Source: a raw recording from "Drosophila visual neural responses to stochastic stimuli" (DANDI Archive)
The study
The authors image neurons of the motion-detection circuit in the optic lobe of living fruit flies viewing visual stimuli. They alter ion channel expression in single cell types to ask how the timing of excitatory and inhibitory inputs to the direction-selective T4 and T5 cells sets speed tuning.

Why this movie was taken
It is one of many recordings collected to measure the responses of identified cell types in manipulated and control flies. This female expresses a dominant-negative eag potassium channel in Mi1, an excitatory medulla input to T4. Mi1 neurons carry GCaMP6f (brighter when calcium rises), imaged by two-photon at 930 nm. One greyscale fluorescence panel; no scale recorded. The clip is an unselected excerpt (raw frames 5689-6468 of 10105), 0 to 59.69 s, 195 frames about 0.31 s apart, each averaging 4 raw frames, so fast changes are blurred. Times assume 13 Hz; the series header says 3 Hz, taken to be an error. The stimulus shown is not stored. Stored frames appear already motion-corrected, so black margins and jumps can occur; horizontal stripes or uniform flicker are probably stray stimulus light. Smoothing 1 px, fixed contrast, gamma 0.9, enlarged 2x; no bleaching correction.

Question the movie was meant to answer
Does Mi1 fluorescence change over time in this manipulated fly during a visual-stimulus session, and if so where and with what time course?

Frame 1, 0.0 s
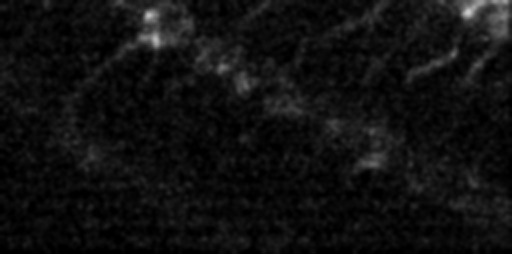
Mi1 neurons carry brightness signals down through the medulla, roughly one cell per column, each looking at its own point in visual space. From other work, L1 reports light decrements and releases inhibitory glutamate onto Mi1, so a local brightening relieves that inhibition and Mi1 depolarizes. Calcium enters its arbors, and its cholinergic terminals in layer M10 excite T4 dendrites. Eag potassium channels would normally help repolarize the membrane; blocking them with the dominant-negative subunit could prolong or enlarge Mi1 responses, shifting the timing of excitation that T4 compares with its other inputs. GCaMP6f reports the calcium side of this, filtered by the indicator's own kinetics.

Here the Mi1 arbors appear as a row of separate, dim patches, probably neighbouring columns cut within one medulla layer, though the layer cannot be identified from this frame. Thin unbranched neurites, including two in the close-up, are probably the axon shafts or cell-body fibres that link arbors across layers. Two clusters, one at each end of the upper edge of the imaged tissue, are much brighter, but expression level, focus and calcium all set brightness, so this does not show that those cells are active. Most of the arbors look dim, a provisional baseline against which later calcium changes can be judged.

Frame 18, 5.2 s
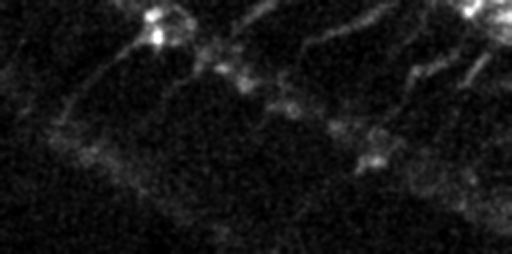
Mi1 neurons fluoresce more strongly by the end of this interval, in arbors and connecting neurites alike. The rise is uneven: the arbors are dim until about 2.5 s, partly brighten at 3.4–3.7 s, slip back by 4.6 s, then are clearly brighter at 5.2 s. Faint stripes, probably stray light from the visual display, disappear after about 4.3 s, just before the final gain, so a change in what the fly sees probably drives it by depolarizing Mi1 and admitting calcium along whole cells. Thin neurites also come into view and sharpen, so a slight shift of the tissue into focus may add to the gain. The dark tissue between arbors barely brightens, which argues against stray light alone. One rise cannot reveal slowed repolarization from the eag block.

A fainter second band, barely visible at the start, strengthens parallel to the first, joined to the bright left-hand cluster by a neurite. These are probably Mi1 arbors in two medulla layers linked by an axon shaft; from other work, Mi1 has dendrites in M1 and M5 and output in M9–10 (PMC6845231). The left-hand cluster therefore looks like part of the original row, rather than a separate group.

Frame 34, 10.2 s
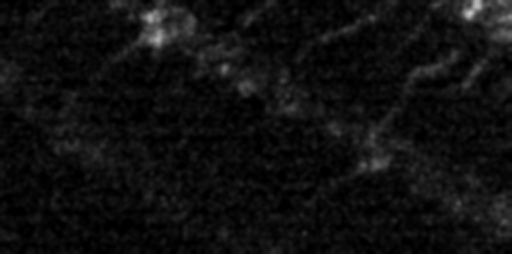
Mi1 neurons hold their raised fluorescence from 5.2 s, peak near 8.0 s, then dim together between 9.2 and 10.2 s, as both arbor bands, the neurites and the bright clusters all fade. The display stripes, absent since about 4.5 s, return at 9.5 s, so this fall probably follows a second change in the visual stimulus: Mi1 repolarizes, calcium is pumped out and GCaMP6f fluorescence declines. The raised phase therefore probably matches one stimulus epoch of about 5 s, and without a control its length cannot be credited to the eag block.

Focus adds smaller changes. The lower part of the bent neurite is clear at 6.8 s, nearly gone at 8.6 s while its upper part stays bright, and clear again at 9.2 s, probably because small tissue movements carry it through the imaging plane.

When in focus, that neurite reaches an arbor in the upper row, and a faint process leaves the arbor's far side toward the second band. This supports a columnar Mi1 fibre linking layers.

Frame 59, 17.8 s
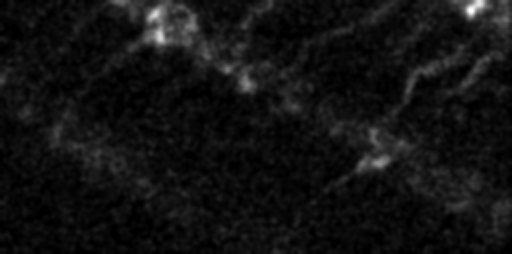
Mi1 neurons stay mostly dim for about five seconds, then brighten again between 15.7 and 16.6 s in both arbor bands and several neurites, and largely hold that level at 17.8 s. The display stripes stop again at about 14.5 s, about 10 s after they first stopped, and a brief gain at 14.8 s precedes the steadier rise. A repeated stimulus epoch that depolarizes many columns and lets calcium in is therefore the likeliest cause, though two rises do not establish a rhythm.

The dim phase is not uniform. At 12.6–14.2 s the left-hand cluster is dim while the right-hand one is very bright. The right-hand cluster lies outside the row, slightly farther from it than the second band is on the other side, so it probably belongs to a third Mi1 layer whose signal follows the stimulus differently, or which moves into focus separately. Tissue movement does contribute: the left cluster resolves into a ring at 15.4 s, before most of the brightening, and the process running from the lower arbor toward the second band lengthens into view at 17.8 s. No eag effect can be read here.

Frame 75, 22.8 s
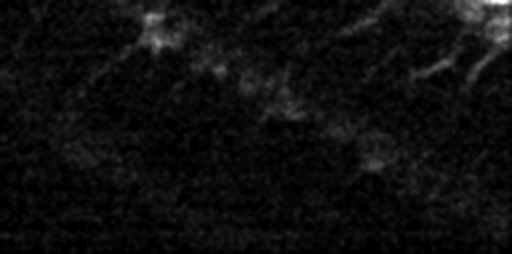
Mi1 arbors stay near the peak of this second rise from about 18.5 to 19.7 s, then fade unevenly over roughly three seconds, leaving both bands dim by 22.8 s. The fade begins as the display stripes return at about 19.7 s, so the end of a stimulus epoch probably starts it. GCaMP6f itself decays faster than this, so Mi1 calcium is probably falling gradually, from waning input or slow clearance. Slowed repolarization from the eag block could lengthen such a tail, but nothing here tests that.

The row fades as a whole, its far end together with the left-hand cluster, so a simple tilt along the row is unlikely. By contrast, the right-hand cluster and two neurites near it, in the probable third layer, stay bright or brighten, as in the previous dim phase. Focus also shifts: the bent neurite loses its lower limb and the left-hand ring loses its outline.

At 18.8 s the left-hand fibre runs unbroken to the second band, and another process leaves the central arbors toward it, strengthening the reading of parallel Mi1 fibres linking two layers.

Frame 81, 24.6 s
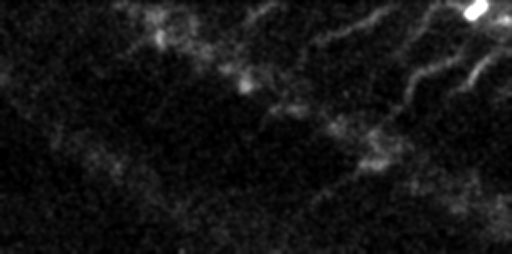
Mi1 neurons begin a third rise in fluorescence: both arbor bands gain some signal at 24.0 s, the left-hand cluster and the neurites slip back at 24.3 s while the lower arbor keeps rising, and all are clearly brighter by 24.6 s. The display stripes vanish at that moment. They have now stopped at about 4.5, 14.5 and 24.5 s, a regular ten-second cycle that a programmed stimulus would produce, so calcium entry at the start of a new epoch is the likeliest reading of the main step.

Movement adds to it. The bent neurite's link to its arbor is faint at 23.4 s, clear at 24.0 s, nearly lost at 24.3 s and restored at 24.6 s, while its upper part persists. Meanwhile the left-hand fibre shortens. The right-hand cluster resolves into a compact, very bright body and is now intense together with the arbors, so the two tiers are not simply opposed. The rise still says nothing about eag.

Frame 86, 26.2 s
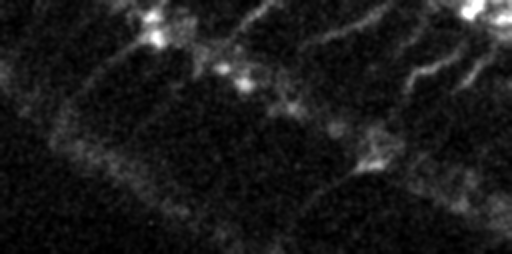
Mi1 arbors carry the third rise further, most strongly in the left-hand cluster and the central compact spots, with the second band also stronger by 26.2 s. Calcium entering several columns after a shared loss of L1 inhibition could produce this, and the spots may be swellings or branch points where a thick neurite concentrates indicator. The gain is weaker in the arbor on the bent neurite, whose lower limb fades as the other arbors peak, so focus again contributes.

The left-hand fibre separates the two causes best. It lengthens from 24.9 s and by 25.8 s runs to the second band, even though the central arbors are dimmer at that moment. Its appearance therefore probably reflects the fibre entering the imaging plane, rather than calcium spreading along it. With the fibre leaving the lower arbor and a fainter one from the central row, it strengthens the picture of parallel Mi1 axons linking two medulla layers. The rise still says nothing about eag.

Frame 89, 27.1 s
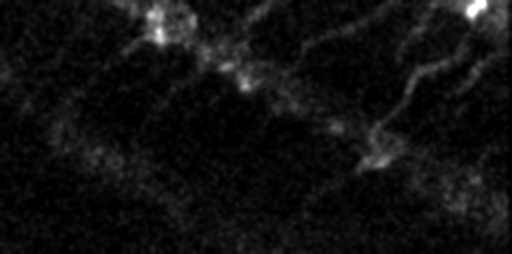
Mi1 neurons lose part of the third rise: the left-hand cluster, central spots and second band are dimmer by 27.1 s, with the clearest drop after 26.8 s. A momentary fall in visual drive could let calcium decline. However, the dark tissue between arbors also darkens in that last step, so a drop in stray stimulus light may account for part of it. The display stripes that accompanied earlier dim phases have not returned, so the stimulus epoch has probably not ended and this may be only a dip. It gives no sign of prolonged calcium from the eag block.

Focus changes as well. The bent neurite's lower limb is thin at 26.8 s and joins its arbor continuously at 27.1 s, although the arbors dim, while the left-hand fibre, clearest at 26.5 s, recedes. Probably the tissue shifted, bringing one Mi1 fibre better into the imaging plane and taking the other out. A neurite farther left also extends toward the upper row, consistent with one fibre per column entering that layer.

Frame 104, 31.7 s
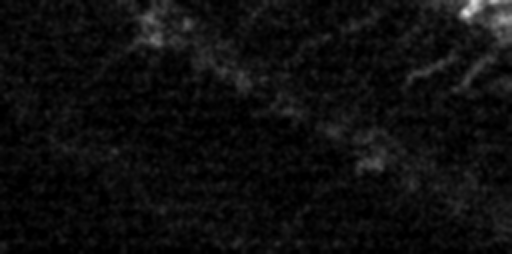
Mi1 neurons dip at 27.4–27.7 s, then recover by 28.0 s, and at 29.2 s the left-hand cluster is almost as bright as at 26.2 s. Both arbor bands then fade from 29.5 s and are dim by 31.7 s, the second band almost to background. The display stripes return at 29.5 s, just as the fade begins, so this raised phase lasted about 5 s and probably ended with its stimulus epoch. The decline over the next two seconds fits calcium falling gradually after the input changes; it is not by itself evidence of slowed repolarization from the eag block.

Focus still contributes. The bent neurite's lower limb is lost at 29.5 s, partly returns at 30.2 s and is gone again by 31.7 s, while its upper limb and a neighbouring neurite outlast the arbor fading. Calcium loss shared by whole cells would probably not spare these segments, so the tissue probably shifted. At 27.7 s a process from the central arbors extends toward the second band despite the dip, supporting another columnar fibre linking the layers.

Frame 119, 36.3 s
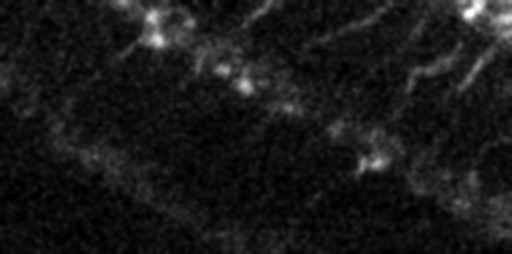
Mi1 arbors in the upper row and second band stay mostly dim until about 35.7 s, then brighten within about 0.6 s into a fourth rise. The central arbors brighten briefly at 32.0–32.3 s, fall back by 33.2 s and partly recover by 34.8 s before that step. The right-hand cluster does the opposite: it reaches its brightest at 32.3–34.2 s with its neighbouring neurites, while the left-hand cluster is at its dimmest. The display stripes stop at about 34.5 s, again on a ten-second cycle, so calcium entry driven by the new stimulus epoch is likely, although the row lags this change by about 1.5 s. The compact central spots stand out again as in the third rise, so they are probably fixed parts of the arbors.

Focus still matters. At 33.8 s, with most arbors dim, the bent neurite reaches its arbor and a process continues beyond it toward the second band, strengthening the case for one fibre crossing both layers. By 36.3 s that link is fainter although the arbors are brighter. No eag effect can be read from the rise.

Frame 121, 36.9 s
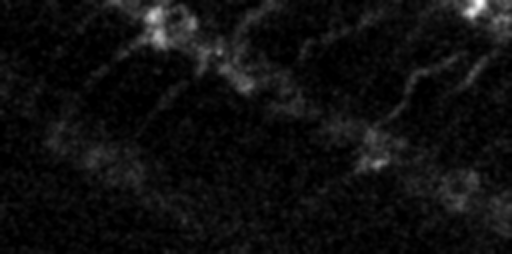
Mi1 neurons reach the top of the fourth rise at 36.6 s, then dim by 36.9 s in the central arbors, lower arbor and second band. Falling calcium could contribute, since GCaMP6f can lose about half its signal in roughly 0.3 s (in hippocampal dendrites, PMC5138832). The dark tissue near the row also darkens, suggesting less stray light, and the display stripes remain absent, so the stimulus epoch itself has probably not ended.

Tissue movement is evident too. As the arbors dim, the bent neurite becomes continuous with its arbor, the central spots blur, and an arbor further along the row resolves into a ring. The same pairing of arbor dimming with a clear neurite link occurred at 27.1 s, so part of these falls may reflect a recurring shift of the imaging plane. The third phase rebounded after such a dip, so this need not end the fourth, and no eag effect can be read.

At 36.6 s the left-hand fibre reaches the second band while fibres from the central and lower arbors head the same way, the clearest view yet of parallel columnar Mi1 axons.

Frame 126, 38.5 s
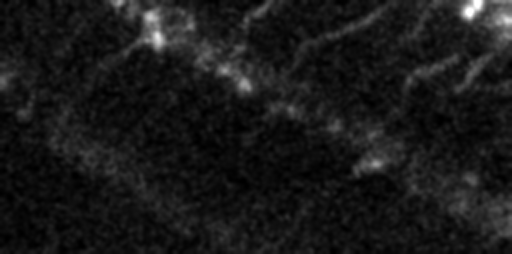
Mi1 neurons stay low at 37.2 s, then regain much of their fluorescence by 37.8–38.5 s. The left-hand cluster and central spots recover most clearly, and the second band, still diffuse, returns by 38.5 s to about three quarters of its 36.6 s level once the surrounding tissue is subtracted. The display stripes are still absent, so renewed calcium entry under the continuing stimulus epoch is plausible. The tissue between arbors also brightens by 38.5 s, after being darker toward the second band at 38.2 s, so stray light probably supplies some of the gain.

Focus still changes from step to step. The bent neurite's lower limb thins at 37.5 s, joins its arbor at 37.8 s and nearly vanishes by 38.5 s, while its upper limb persists. At 37.8 s the link is complete although the arbors are brightening, so the pairing of a clear link with arbor dimming that I proposed at 36.9 s does not hold. At that moment, and at 38.2 s, the neurite, its arbor and the process beyond form one path toward the second band, again supporting a single Mi1 fibre crossing both layers. No eag effect can be read.

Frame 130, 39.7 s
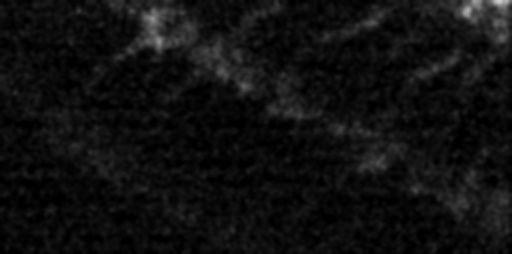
Mi1 neurons brighten a little further to 38.8–39.4 s, then dim abruptly by 39.7 s in both arbor bands, the left-hand cluster and most neurites. The display stripes return between 39.4 and 39.7 s, so this fall coincides with the ten-second stimulus cycle and the fourth phase has probably ended: repolarization and calcium clearance would lower the signal everywhere. So large a loss within one 0.3 s step is near the limit for GCaMP6f decay, and the central spots also blur into their arbors, so some defocus probably adds to it. It reveals nothing about eag.

Before the drop, the bent neurite joins its arbor at 38.8 s, while fibres leave the central and lower arbors toward the second band. At 39.1 s the left-hand fibre nearly spans the gap too. These fibres then shorten or fade by 39.4 s, while the arbors remain bright, so tissue movement probably precedes the main dimming.

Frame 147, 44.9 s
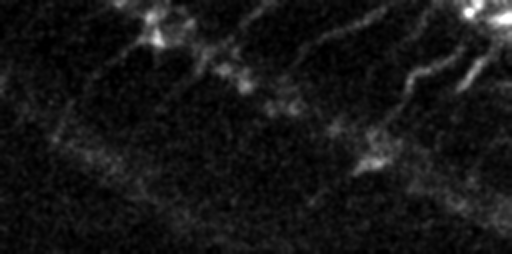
Mi1 arbors in the row and second band stay dim until about 44.6 s and brighten clearly only at 44.9 s, starting a fifth rise. During the dim phase the probable third layer behaves differently: the right-hand cluster and the two neurites beside it brighten strongly from 41.8 s and peak at 42.5–43.1 s, while the left-hand cluster shows only a brief gain and then dims again. Voltage should spread through an Mi1 cell in milliseconds, so this is not a signal travelling down the axons. These arbors may favour the other half of the stimulus, or refocusing may lead, since the neurites also sharpen. The display stripes end at about 44.5 s, and the row rises within half a second, so its calcium probably follows the new stimulus epoch. Slightly brighter tissue between arbors suggests a little stray light too.

At 44.9 s the bent neurite joins its arbor again and the left-hand fibre nearly spans to the second band, as expected of Mi1 axons linking layers. This rise arrives on the same ten-second cycle as those before it, but says nothing about eag.

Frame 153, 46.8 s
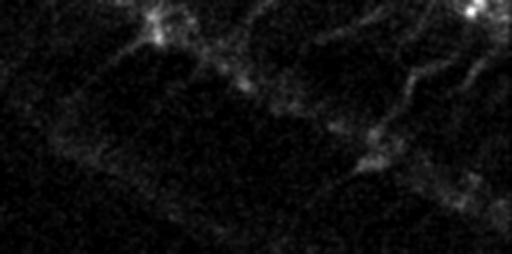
Mi1 neurons show two dips during the fifth rise, of different character. At 45.5 s the left-hand cluster and neurites fade while the bent neurite's lower limb breaks up, yet the second band and the far end of the row do not fade; by 45.8 s the cluster, central spots and neurite link all strengthen. That uneven loss and recovery within about 0.6 s is probably tissue passing briefly out of focus. From 46.2 to 46.8 s both bands, the left-hand cluster and the neurites fade again, yet the bent neurite stays joined to its arbor, so loss of that fibre from the imaging plane explains this decline less well. The display stripes remain absent, so the epoch has probably not ended; weaker visual drive within it, or adaptation, could lower calcium. From other work, Mi1 calcium decays from an initial peak to a plateau within 2 s of a light step (PMC6845231). The tissue between arbors also darkens, so less stray light may contribute.

At 45.2 s a fibre from the central arbors extends partway toward the second band, and at 45.8 s the left-hand fibre nearly completes the crossing, again fitting parallel Mi1 axons. No eag effect can be read.

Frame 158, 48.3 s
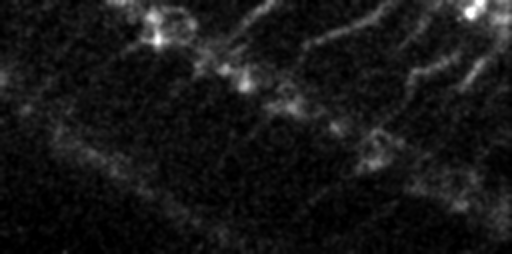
Mi1 neurons stay dim until 48.0 s, then brighten within one 0.3 s step in both arbor bands, the left-hand cluster, the right-hand cluster and several neurites. The display stripes have not returned, so this is probably the fifth phase resuming within the same stimulus epoch. A rise this fast is within GCaMP6f's reach, so calcium entering many columns after a shared release from L1 inhibition is plausible, and its appearance in all three tiers fits a shared input. The preceding trough, a little over 1 s long, was also long enough for calcium and indicator to decay. The tissue near the row brightens too, so stray light may add to the step.

Tissue movement accompanies the rise. The left-hand cluster and lower arbor resolve into rings and neurites above the central row sharpen, whereas the left-hand fibre, nearly spanning the gap at 48.0 s, shortens and the bent neurite's lower limb stays faint. Shared calcium entry alone would not make some fibres fade. A different fibre now leaves the central arbors toward the second band, probably another Mi1 axon entering the imaging plane. No eag effect can be read.

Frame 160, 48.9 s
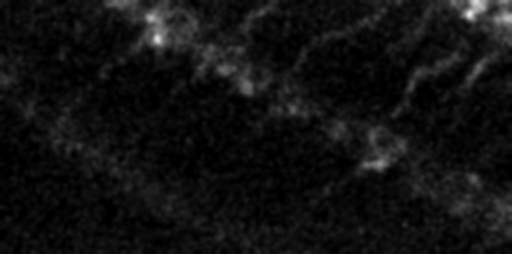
Mi1 neurons do not sustain the brightening of 48.3 s: both arbor bands and most neurites fade by 48.6 s, and the central spots and second band remain weak at 48.9 s. The peak lasted only about one frame. A brief pass through focus could produce that, but so could a fluctuating stimulus: in the stretches without display stripes, the dark tissue's stray light jumps from frame to frame, so the input to Mi1 probably varies quickly too.

Movement is clear at 48.6 s, when the rings of the left-hand cluster and lower arbor blur while the left-hand fibre lengthens toward the second band and the central fibre is lost. By 48.9 s those rings and the bent neurite sharpen again, yet the central spots stay broad and dim. Falling calcium could hold them down, but the plane may simply have returned at a different depth. Neither possibility reveals an eag effect.

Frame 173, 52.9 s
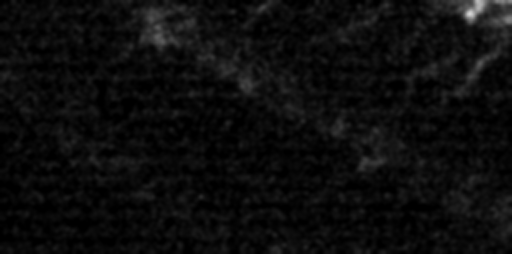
Mi1 neurons fade over about four seconds rather than in one drop. Both arbor bands lose signal unevenly from 49.5 s, and by 52.9 s the second band is almost at background. The display stripes return at about 49.5–49.8 s, so the fifth phase has probably ended with its stimulus epoch. As with the fall after 19.7 s, the tail is too slow for GCaMP6f decay alone, so Mi1 calcium is probably declining gradually as the shared input weakens or is cleared slowly.

Focus also changes: the bent neurite's lower limb is nearly lost by 51.4 s, while the neurite beside it is strongest at 51.7 s and, like the right-hand cluster, outlasts the arbors. Yet at 52.3 s the left-hand cluster's ring, its fibre and a central spot are well resolved although most arbors are dimmer than at 48.9 s, which favours real calcium loss. In the last step blurring probably adds some defocus. This slow fall is not evidence of an eag effect without a control given the same stimulus.

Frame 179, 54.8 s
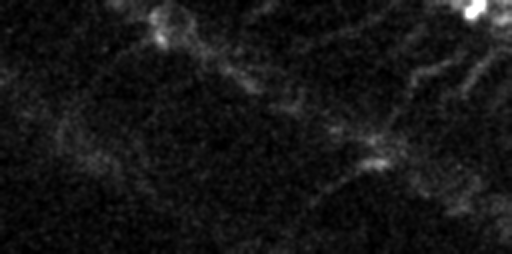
Mi1 neurons begin another rise in fluorescence, with fibres appearing before most arbors brighten. The neurites beside the right-hand cluster and the left-hand fibre strengthen at 53.5 s, weaken at 53.8 s and return at 54.2 s, while the central arbors and second band stay weak. Only at 54.8 s do the left-hand cluster, central row and second band gain clearly; the lower arbor leads them from 54.2 s. Voltage spread within a cell is too fast to explain this order, so those fibres probably move into focus first. The display stripes fade out between 54.5 and 55.1 s, so calcium entry at the start of a new stimulus epoch probably drives the arbor step, though the left-hand cluster also sharpens into a ring and the tissue between arbors brightens slightly.

From 54.5 s the bent neurite, its arbor and the process beyond again form one path toward the second band, the expected course of one Mi1 fibre. Six rises have now followed the end of the stripes once every ten seconds, which points to repeated stimulation rather than slow tissue movement, but does not test eag.

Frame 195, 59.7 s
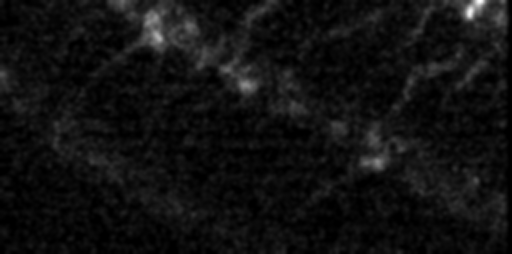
Mi1 neurons stay bright through most of this last rise, with dips at 57.8 and 58.8 s and a strong peak at 59.1 s in the left-hand cluster, central spots, second band and far end of the row. By 59.7 s all of these are falling, and the display stripes have returned, so the stimulus epoch has probably just ended. In the 58.8 s dip the bent neurite stays joined to its arbor, so a brief loss of calcium is plausible as the visual drive fluctuates. The blank margin at one edge shows that the tissue has shifted sideways, so small differences between arbors need not mean that columns respond differently.

The left-hand fibre reaches the second band at 56.3 s, is a short stump at 58.2 s beneath a still-bright cluster, and spans the gap again at 59.7 s. Focus changes explain that better than calcium, while the full crossing again fits an Mi1 axon linking two layers. Mi1 fluorescence therefore rises and falls every ten seconds with the display, probably as visually driven calcium, with focus flicker on top. Any eag effect remains unresolved without knowing the stimulus.

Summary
Mi1 neurons carry brightness signals through the medulla, roughly one per column. From other work, brightening relieves L1 inhibition of Mi1, calcium enters, and Mi1 excites T4. Here Mi1 arbors form a row and a fainter parallel band, linked by thin axons; the left-hand fibre spans the gap at 25.8, 36.6 and 59.7 s. The right-hand cluster lies on the row's other side and probably belongs to a third layer, as expected for arbors in M1, M5 and M9–10 (PMC6845231).

The row and second band brightened in six phases on a ten-second cycle, roughly 5–9.5, 15.7–20, 24.6–29.5, 36–39.5, 45–49.5 and 55–59.5 s. Faint stripes of stray display light marked the other half of each cycle, stopping near 4.5, 14.5, 24.5, 34.5, 44.5 and 54.5 s, so the phases almost certainly follow the visual stimulus. The row kept the same pattern and sharpness in both halves, which points to calcium rather than focus. Focus, stray light and possibly real input fluctuations add changes of a frame or two. No lasting change in arbor shape was evident.

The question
Yes. Mi1 fluorescence rises and falls every ten seconds, high for about 4–5 s. Above background, the left-hand cluster, central spots, far row and second band are about 1.6 times brighter in the stripe-free half, the lower arbor 1.2 times, and the right-hand cluster shows no overall gain. The rise takes about 1–2 s after the stripes stop. When they return, signal drops within about 1 s, then declines further for 2–3 s; the fall at 39.7 s coincides with their return. Mean stray light hardly differs between halves, so it cannot explain the rise. A control fly and another fly with the eag block show the same ten-second cycle with arbors brighter in the stripe-free half, while an earlier clip from this animal changes little. Because the stimulus content is unknown and the fields differ, no eag effect can be judged.

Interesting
1. In the stripe-free half the stray light jumps about three times more from frame to frame, although its mean is similar. The display may then be flickering, and Mi1, which favours light increments, could gain calcium from fluctuation without more light on average. The locking is very secure, this cause is a guess. Aligning traces with the stimulus log would test it.

2. Some Mi1 arbors resolve into rings, on the left and farther along the row at 36.9 s. Mi1 branches may surround a column core occupied by other neurons; in the larval medulla, Mi1 occupies a grid around the R7 and R8 growth cones (PMC12346307). I am moderately sure of the rings and unsure of the explanation. A focal stack with photoreceptor and membrane markers would test it and exclude cell bodies.

3. The right-hand cluster is brightest late in the striped half and early in the next, as at 32.3 and 43.1 s, when the row is dim. That layer may respond differently, its columns may view another part of the display, or it may move through focus. Confidence in any cause is low. Imaging all three layers of identified columns with a calcium-insensitive red marker would distinguish them.

